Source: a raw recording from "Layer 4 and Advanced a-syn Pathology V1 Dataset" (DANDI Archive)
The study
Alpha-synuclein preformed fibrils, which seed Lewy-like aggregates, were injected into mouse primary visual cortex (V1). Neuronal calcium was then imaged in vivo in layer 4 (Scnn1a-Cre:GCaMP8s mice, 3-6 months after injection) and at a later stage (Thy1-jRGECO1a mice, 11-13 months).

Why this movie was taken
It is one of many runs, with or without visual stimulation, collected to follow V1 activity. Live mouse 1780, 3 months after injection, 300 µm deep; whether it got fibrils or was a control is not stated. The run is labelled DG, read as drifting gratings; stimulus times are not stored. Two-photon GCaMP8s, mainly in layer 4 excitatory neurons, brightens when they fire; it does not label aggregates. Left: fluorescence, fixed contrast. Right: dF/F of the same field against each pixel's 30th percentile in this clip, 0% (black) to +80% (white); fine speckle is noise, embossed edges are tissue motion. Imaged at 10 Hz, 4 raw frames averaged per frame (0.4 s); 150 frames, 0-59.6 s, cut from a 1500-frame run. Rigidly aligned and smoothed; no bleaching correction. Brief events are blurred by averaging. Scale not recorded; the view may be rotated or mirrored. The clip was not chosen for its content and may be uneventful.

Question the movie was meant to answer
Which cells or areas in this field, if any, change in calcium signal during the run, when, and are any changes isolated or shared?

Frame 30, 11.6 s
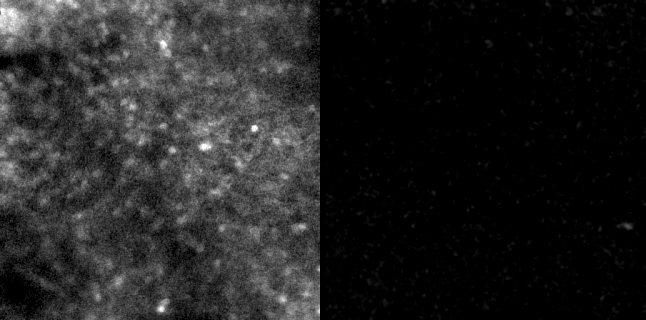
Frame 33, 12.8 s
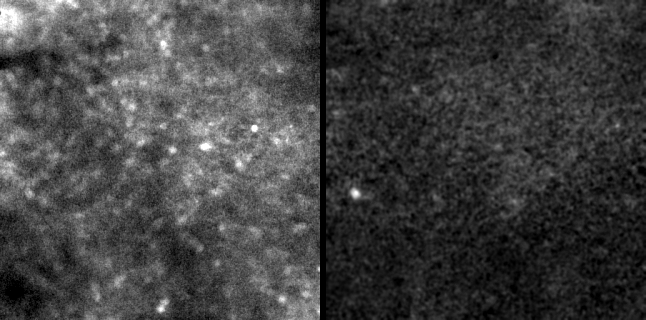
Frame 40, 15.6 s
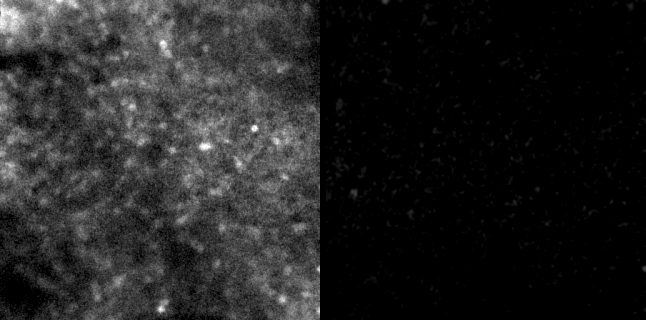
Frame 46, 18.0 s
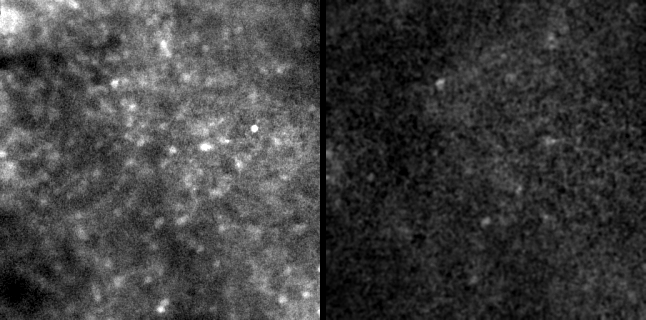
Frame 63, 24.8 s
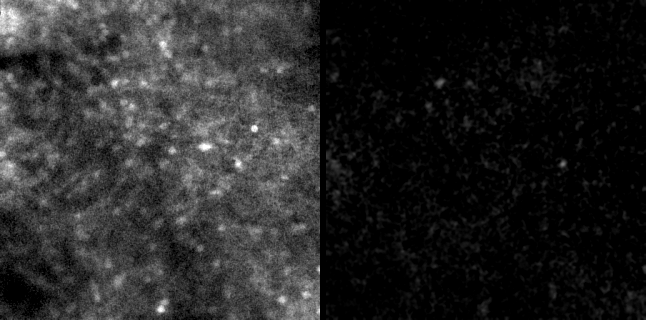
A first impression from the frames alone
The shared signal has a repeating two-hump waveform: a one-frame notch and rebound at nearly the same phase of each 4 s cycle. Frames and notes: within the raised phase, the diffuse signal dips for about one frame at 10.4, 26.4, 38.4, 42.4, 46.4 and 58.4 s and rebounds at 10.8, 26.8, 38.8, 42.8, 46.8 and 58.8 s. These all fall near 2.4 and 2.8 s after a multiple of 4 s. Deep troughs cluster near 0-0.4 s. Sharp drops at 18.4 and 34.4 s and a fall at 22.4 s match the notch phase, though without an equally clear rebound. The notes treated these dips as separate flickers. Inference: a fixed notch is what a stimulus with a transition in each cycle would give, such as an onset response followed by an offset response. A display-locked light or detector transient could also do it. Either would be stronger evidence of external timing than the 4 s spacing alone.

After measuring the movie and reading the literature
Brain glow dips once in each four-second cycle
In one of six recordings of mouse visual cortex, the diffuse calcium glow rises and falls about every 4 seconds and dips for one 0.4-second frame at the same point in 12 of 15 cycles, most likely because many neurons respond together to a repeating visual stimulus, although no stimulus times were stored to test this.

Layer 4 of visual cortex is dense with processes of the labelled cells, so a two-photon field carries a diffuse calcium glow that sums many neurons. In this run the glow follows a 4 s rhythm. The first reader saw a one-frame dip and rebound at a fixed point of the raised phase.

What cannot be tested comes first: there are no stimulus times, no body or eye record, no structural channel and no 10 Hz frames. The cause is therefore inferred.

The dip is there. It is a strict local minimum in 12 of 15 cycles (p = 0.00015) and averages 4.8 +/- 1.0 %. Cycles the reader had not listed show it more weakly, 2.95 +/- 1.04 %. Seven of 19 clear dips fall at other phases, and the first cycle is opposite in sign.

Averaging matters. Ten averaged frames make exactly 4 s, so an oscillation at 1.0 Hz, or 1.5 Hz after aliasing, can look like a fixed notch. Removing a 1.0 Hz line leaves only 1.5 +/- 1.0 %, but that component is not steady, varying about tenfold between cycles.

Is it tissue or instrument? Injected uniform light changed all brightness classes equally and left puncta contrast alone. The observed dip scales with brightness and puncta contrast falls 3.5 %. Gain would change everything by one fraction. The dip instead ranges from 2.7 to 6.8 % across the field, with a map that repeats between odd and even cycles (r = 0.88), and the dominant hump differs down the left side in 15 of 15 cycles. Yet at the notch the puncta do not differ clearly from the mean (t-test p = 0.25), so some gain or axial-motion contribution remains possible. Lateral shift and sharpness do not follow the dip; axial motion can imitate activity in V1 (PMC7318612).

It repeats in none of five other movies, although two share the 4 s rhythm and a full-size notch would have been found. A weaker one could be missed.

The best reading is a shared, stimulus-timed calcium response with structure inside each presentation (about 65%). The reader's onset-then-offset account is one possibility among several, untested; display light is disfavoured.

The record gives no schedule and no associated paper was found. Grating-driven diffuse signals are known in Scnn1a-Cre layer 4 (PMC6971207) and in layer 2/3 (PMC5519560). What is left as new is a timing detail in one clip, with nothing linking it to fibrils.

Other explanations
1. Additive monitor light or detector offset as sole cause, about 3%. An injected uniform offset changed the notch equally at F 89 and 166 (6.6, 6.9) and puncta contrast by only 0.03 %; observed 3.7 to 8.4 units and 3.5 %. 
2. Laser or detector gain flicker, about 8%. For: scaling with brightness; puncta contrast at the notch not clearly different from the mean. Against: an injected 5% gain changed both equally (5.1, 5.0), and pure gain cannot give a reproducible 2.5-fold gradient or a different dominant hump by position. 
3. Stimulus-locked axial motion (startle, blink, breathing), about 14%. It could be graded and gain-like. Against: frame-to-template correlation flat (0.919-0.924); small axial motion not excluded. 
4. Ongoing oscillation or electrical/physiological line commensurate with 4 s after 0.4 s averaging, about 6%. For: a 1.0 Hz line absorbs most of the notch. Against: its envelope varies about tenfold. 
5. Chance or event selection, about 2%: checks. 
6. Internal brain rhythm without a stimulus, about 2%.

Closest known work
Nearest: PMC6971207 (opened), endoscopic GCaMP in Scnn1a-Cre layer 4: diffuse neuropil responds to phase-reversing gratings and was also analysed for drifting gratings (3 s on, 5 s gray, 2 Hz). Same cell class and diffuse signal; reports mean amplitudes, no two-hump waveform in the passages read. What is left as new: only the within-presentation notch and its spatial grading, in one clip. 
PMC5519560 (opened in part): two-photon L2/3 neuropil, reliable and field-wide responses to drifting gratings; different layer, 0.5-0.6 s stimuli, no notch in passages read. 
PMC4537103 (opened in part): early response and late reactivation after a grating flash; L2/3 cells, flashes. 
PMC7092962 (opened in part): layer 4 with 1.5 Hz gratings, imaged at 0.8 Hz, too slow. 
PMC7318612 (opened in part): axial motion can imitate activity in V1. 
PMC8643497 (opened in part): a-syn cortical imaging; no grating or neuropil waveform in passages read.

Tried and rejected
A check is discarded: it read an array already linearised by a check, so values were linearised twice; redone in a check. Puncta in a check included saturated ones; redone without them in a check. Linking the notch to stimulus offset by counting from recording start was dropped: the rhythmic runs have different absolute phases (hand arithmetic from record offsets and). Averaging and excerpting: the 4-frame average and 0.4 s sampling make 4.0 s exactly ten frames, so an oscillation near 1.0 or 1.5 Hz can fold into a fixed notch; averaging cannot by itself lock irregular noise to 4 s, and it limits the notch's width to one bin. Fixed contrast clips some pixels (0.1% high, 1% low). The clip is 600 of 1500 raw frames; the full 10 Hz fold proposed by the first reader could not be done.

